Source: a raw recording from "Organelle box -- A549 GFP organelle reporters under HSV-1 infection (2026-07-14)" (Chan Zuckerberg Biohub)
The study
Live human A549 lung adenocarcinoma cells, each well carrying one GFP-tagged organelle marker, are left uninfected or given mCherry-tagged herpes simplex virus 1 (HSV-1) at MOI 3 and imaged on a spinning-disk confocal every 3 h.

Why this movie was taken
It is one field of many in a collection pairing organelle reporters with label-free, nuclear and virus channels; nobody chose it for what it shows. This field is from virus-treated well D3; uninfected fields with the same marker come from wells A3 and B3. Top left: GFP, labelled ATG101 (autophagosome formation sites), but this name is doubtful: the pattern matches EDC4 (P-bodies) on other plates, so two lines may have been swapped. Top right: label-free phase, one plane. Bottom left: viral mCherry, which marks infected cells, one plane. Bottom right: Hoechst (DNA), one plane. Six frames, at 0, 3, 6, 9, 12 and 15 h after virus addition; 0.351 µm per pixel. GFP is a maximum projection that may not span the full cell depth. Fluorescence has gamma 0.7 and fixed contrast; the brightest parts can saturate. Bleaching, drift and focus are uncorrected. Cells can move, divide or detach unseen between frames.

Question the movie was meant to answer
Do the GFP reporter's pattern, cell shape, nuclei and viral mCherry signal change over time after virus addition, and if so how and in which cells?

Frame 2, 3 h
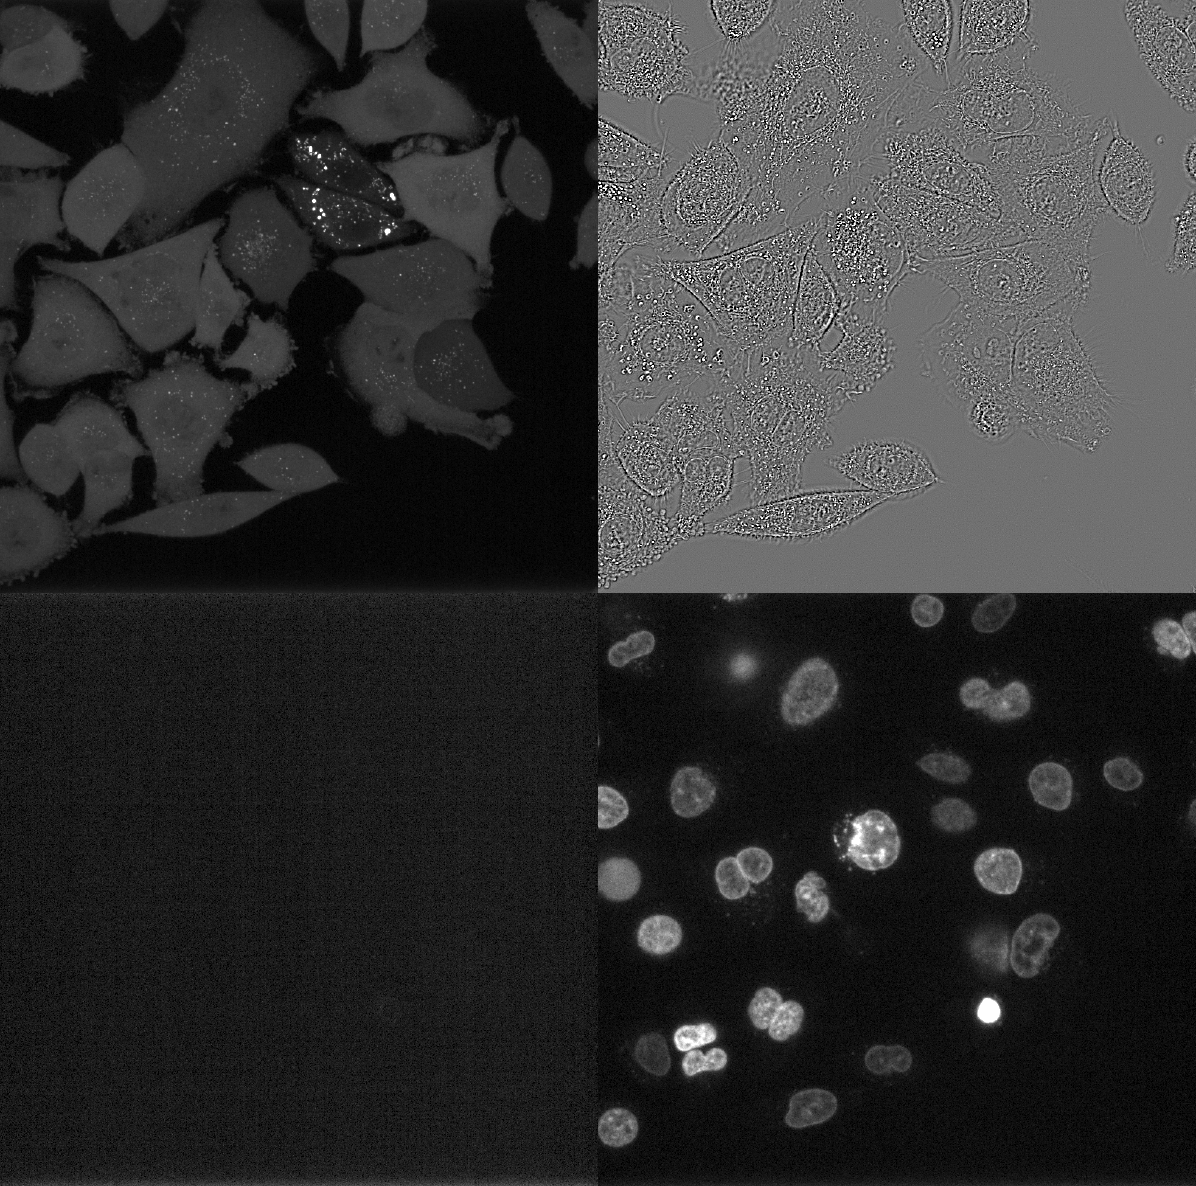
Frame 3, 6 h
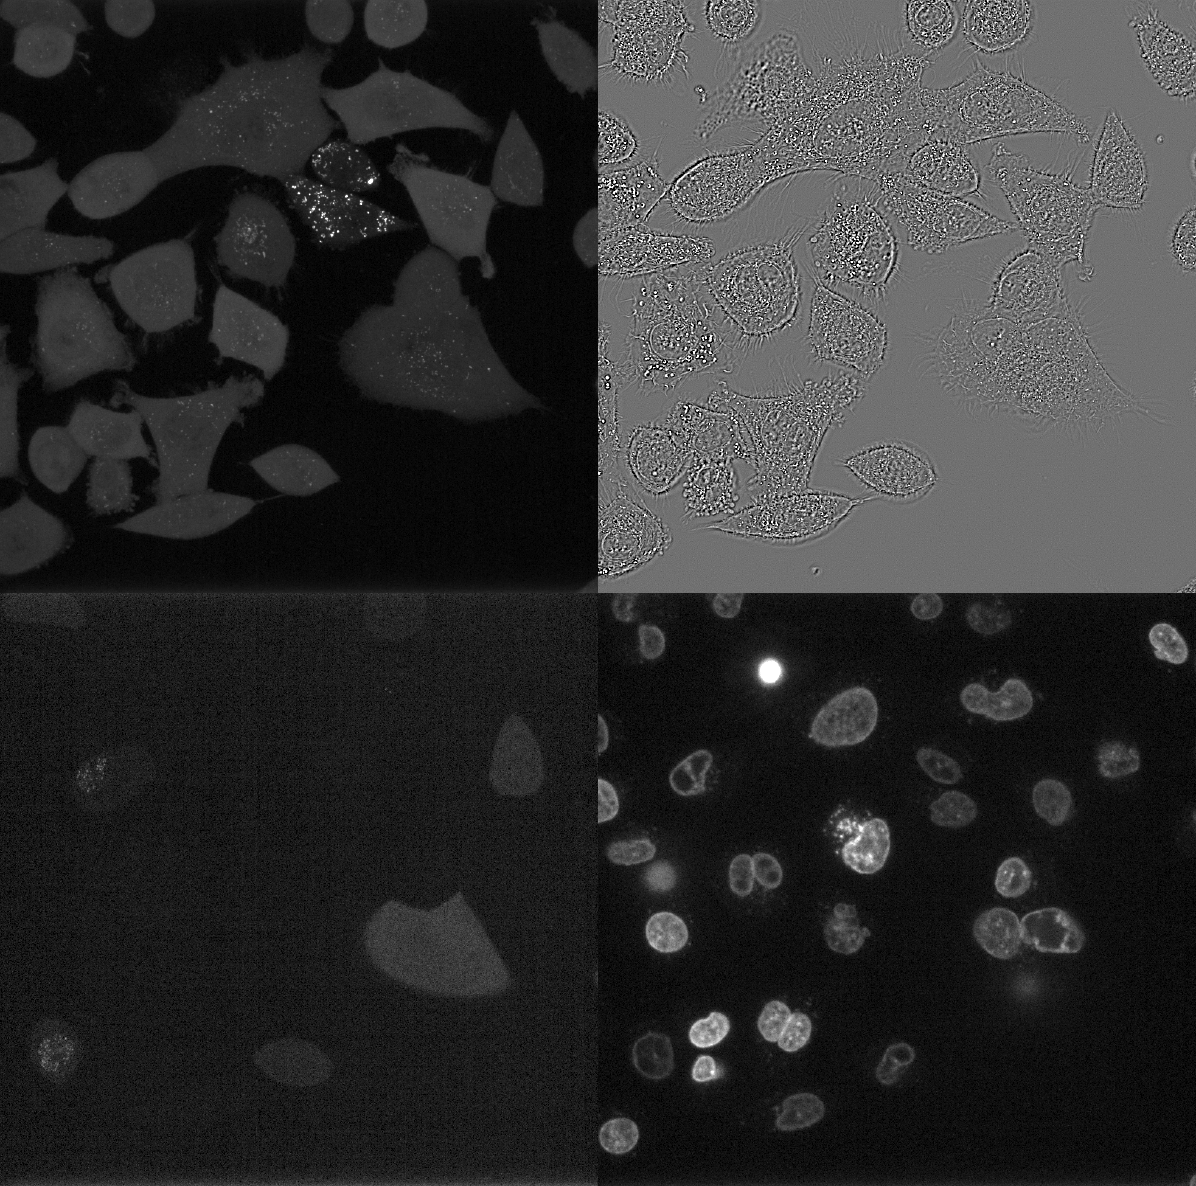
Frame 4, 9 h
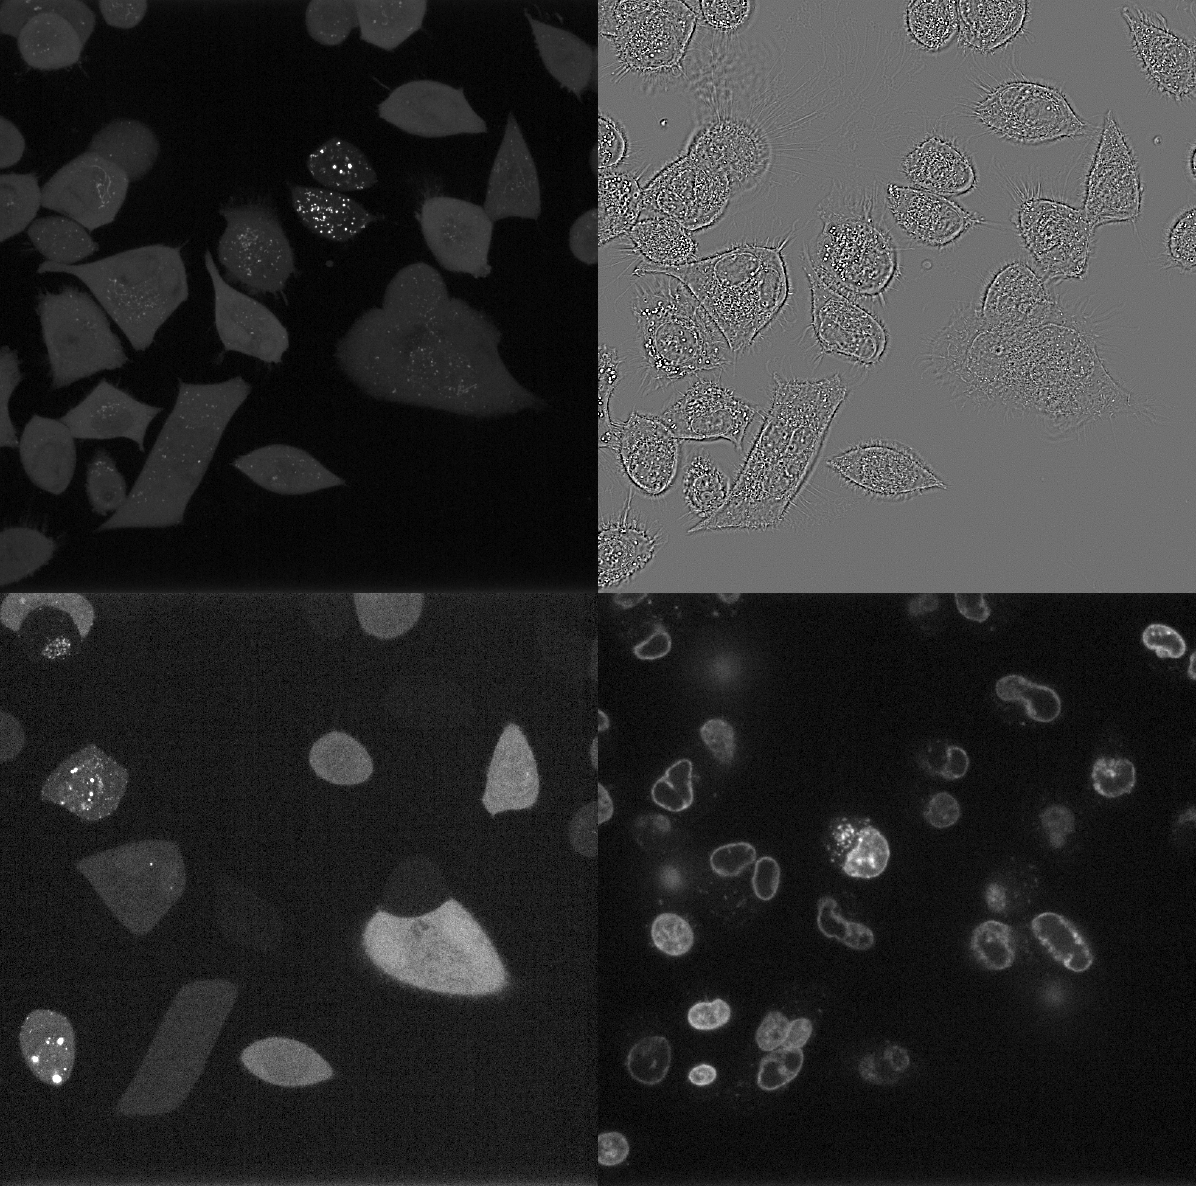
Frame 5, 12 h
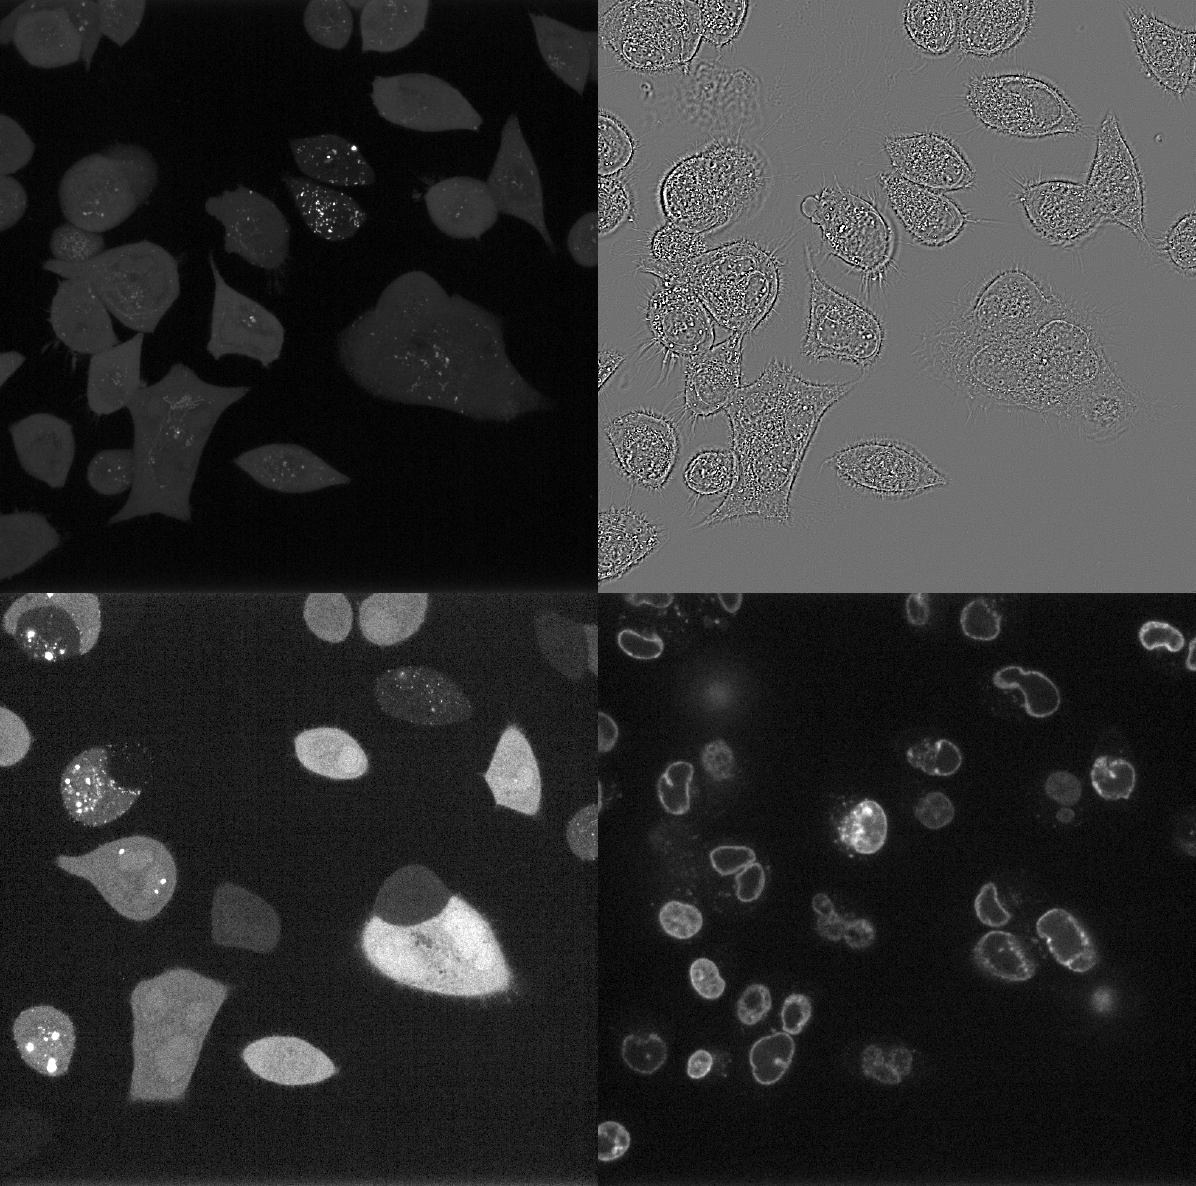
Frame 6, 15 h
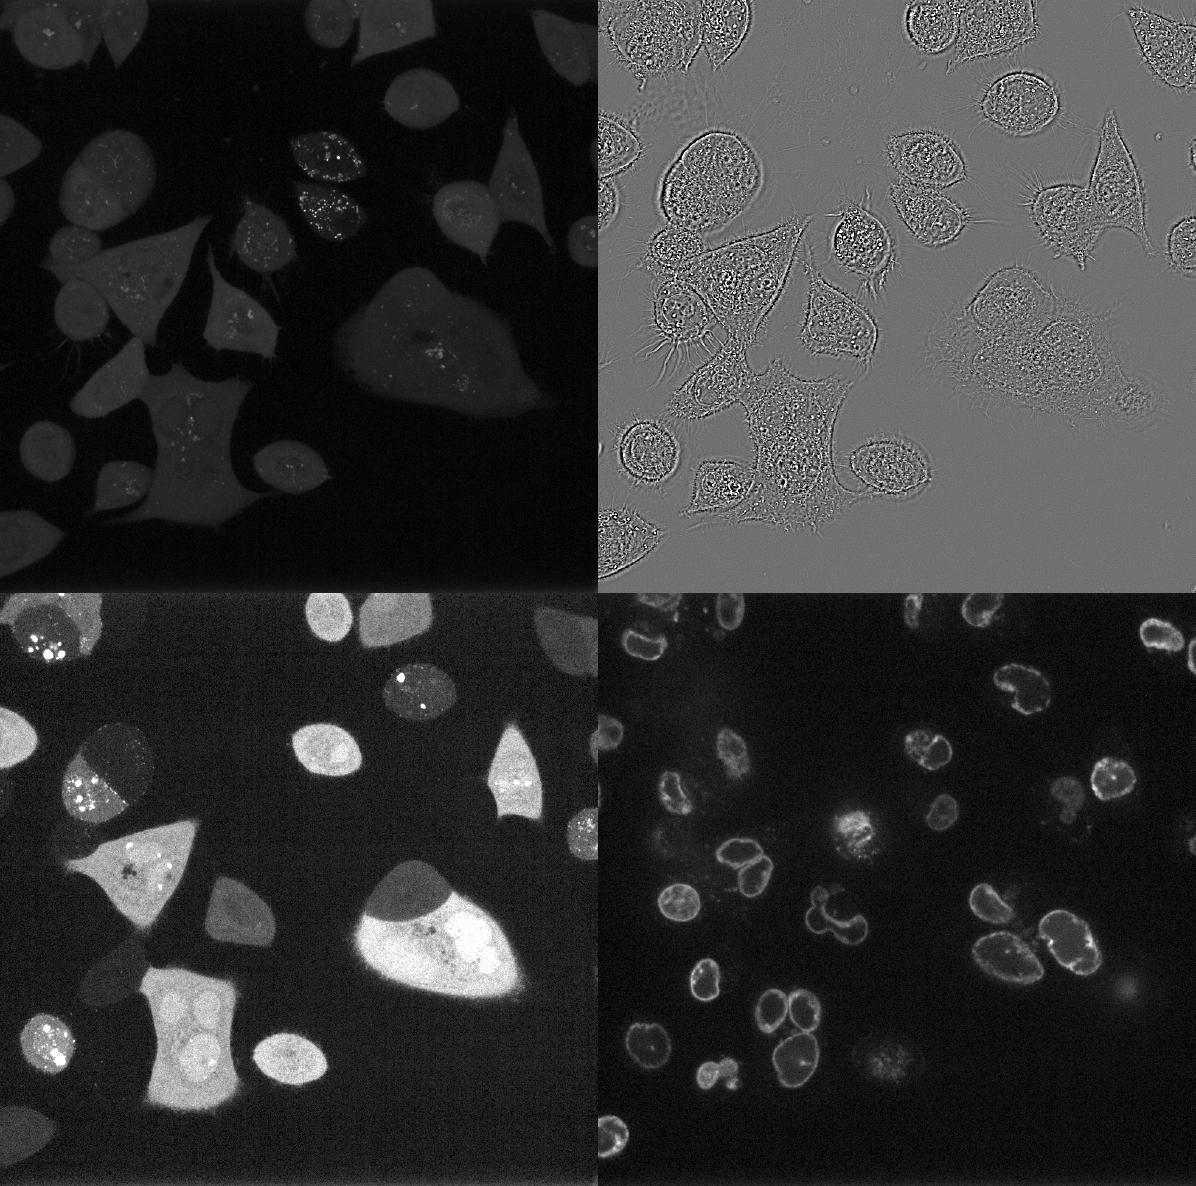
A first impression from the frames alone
MCherry specks line a neighbour that initially has little viral signal of its own, including its far side. Frames: at 12 h tiny specks follow the outline of the neighbour, which has almost no diffuse mCherry; at 15 h specks are on its outer edge and it has weak diffuse signal with still-textured chromatin. Inference: these may be virions or capsid-bearing particles passed from the punctate cell and spread over the recipient's surface before its infection becomes visible, a direct view of cell-to-cell transfer. Late expression of the original inoculum or thin overlapping processes remain possible.

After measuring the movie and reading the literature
Viral specks stud neighbours of infected cells
Small specks of the herpesvirus's red colour appear across a cell pressed against an infected one, including its far edge, in the same 3-hour step in which that cell's own faint viral signal starts; this is probably newly made virus settling on a neighbour, which is already known, and the source of the specks and their part in infecting the cell were not tested.

What was not tested comes first: the origin, identity and depth of the specks, and whether they infected anything. The tagged protein is not named, mCherry is a single plane and frames are 3 h apart.

What is seen is solid. At 9 h the neighbour is at background in mCherry (25.4 vs 25.0) with 0 specks; at 12 h it has 5 and at 15 h 15, up to 21 µm from the donor. They are near the resolution limit, unsaturated and not GFP puncta. Two uninfected movies gave 2 isolated hits in 14 frames. They do not simply line the outline: 11 of 23 lie at the rim and 10 of 23 over the nucleus at 15 h, neither significant.

Projection does not create them, since mCherry is one plane. The GFP outline is a projection, so a speck placed 'on' a cell may lie above, below or just outside it. Downsizing can merge specks; gamma alters brightness, not position.

Did specks come before infection became visible? Of 3 recipients followed, 2 (main and C_3_0) show specks and weak diffuse signal in the same gap, and at 12 h the main neighbour's diffuse signal is flat with distance from the donor, so not glow. One, in C_3_2, has 3 specks at 15 h with no diffuse excess (+0.25 ± 0.27), then 15 with +1.90 ± 0.25 at 18 h. That cell abuts a punctate infected group, so it supports transfer from a neighbour as well as free release.

Evidence against a neat cell-to-cell story: in last frames only 4 low-mCherry cells had 4 or more specks, while about 9 others touching infected cells had 0-3, D_3_5 had no clear case, and a few separate cells had 1-3. In C_3_0 the neighbours are mainly diffuse, so a punctate donor is not required. These hand counts are small and fields share wells.

The best explanation is newly released particles on the surfaces of some neighbours, with the neighbour's own infection caused either by them or by the original inoculum at MOI 3; these data do not choose. Some 15 h nuclear specks may be the neighbour's own foci.

There is no source paper. The nearest paper opened, PMC10883806, filmed capsid-labelled HSV-1 clusters passing to an uninfected cell that became positive about 4 h later, at 1-min intervals. This is a coarser A549 example with scattered specks. Fast z-stacks with an envelope label, antibody after entry, and marked recipient cells would decide.

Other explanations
1) Original inoculum with late expression, specks being the neighbour's own early foci or particles (about 15% as main source; may add to the 15 h nuclear specks). For: diffuse signal starts in the same gap in 2 of 3 recipients; 10/23 specks overlie the nucleus; MOI 3; other cells develop their own nuclear foci. Against: far-edge specks when diffuse signal is only about 4 levels above background, and edge specks without diffuse excess in C_3_2 at 15 h. It remains a full rival for the cause of the infection itself, even if the specks are surface particles. 2) Thin processes of the donor (about 7%). For: GFP shows the cells overlapping at 12 h; C_3_2 specks form lines along cell edges. Against: no continuous red process from a donor with strong diffuse red. One plane cannot exclude it. 3) Noise, bleed-through or debris (about 3%). Against: background and control counts; no GFP match. mCherry-bearing vesicles cannot be told from virions.

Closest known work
PMC10883806 (opened; caption and text read, figure not seen): 1-min live imaging of mRFP-VP26 HSV-1 in Vero cells; particles gather at contacts, and in Fig. 10B a cluster passes on a thin projection to an uninfected cell at about 14 hpi, which gains nuclear capsid protein about 4 h later. Same: fluorescent particles on a neighbour that later becomes positive. Differs: known capsid tag, donor and order seen directly, a bolus instead of scattered specks, Vero instead of A549. PMC8704881 (review, passages opened): released virions stay bound to the producing cell's outer surface; cell-cell and cell-free routes. PMC3432071 (passages opened): GFP-VP26 particles in neighbouring cells and at their nuclei (static), and nuclear VP26 aggregates. Abstracts only: PMC11406995, PMC4256261. Left as new: only an A549 example with particles spread over the whole neighbour.

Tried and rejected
In my first draft I used the C_3_2 elongated cell as a case without donor contact; closer views show it abutting an infected, punctate group, so that argument is withdrawn, as are 'up to 50 µm from a bright cell' as evidence for free spread and the reading of its specks as substrate fibres. The main 9 h mask leaked, replaced by ellipses. The automatic touch/no-touch census gave 19/155 vs 2/202 cell-frames with 3 or more specks (Fisher p=9e-6), but it repeats cells over time, segments roughly and includes cells with their own foci, so it is not used as proof of contact dependence; the hand count shows most touching dim cells lack many specks. Rim and nuclear enrichment: not significant. Off-cell specks: 0 in C_3_2 frames 3-6 and 4 in frame 7, so detections off cells are rare but not zero late on.

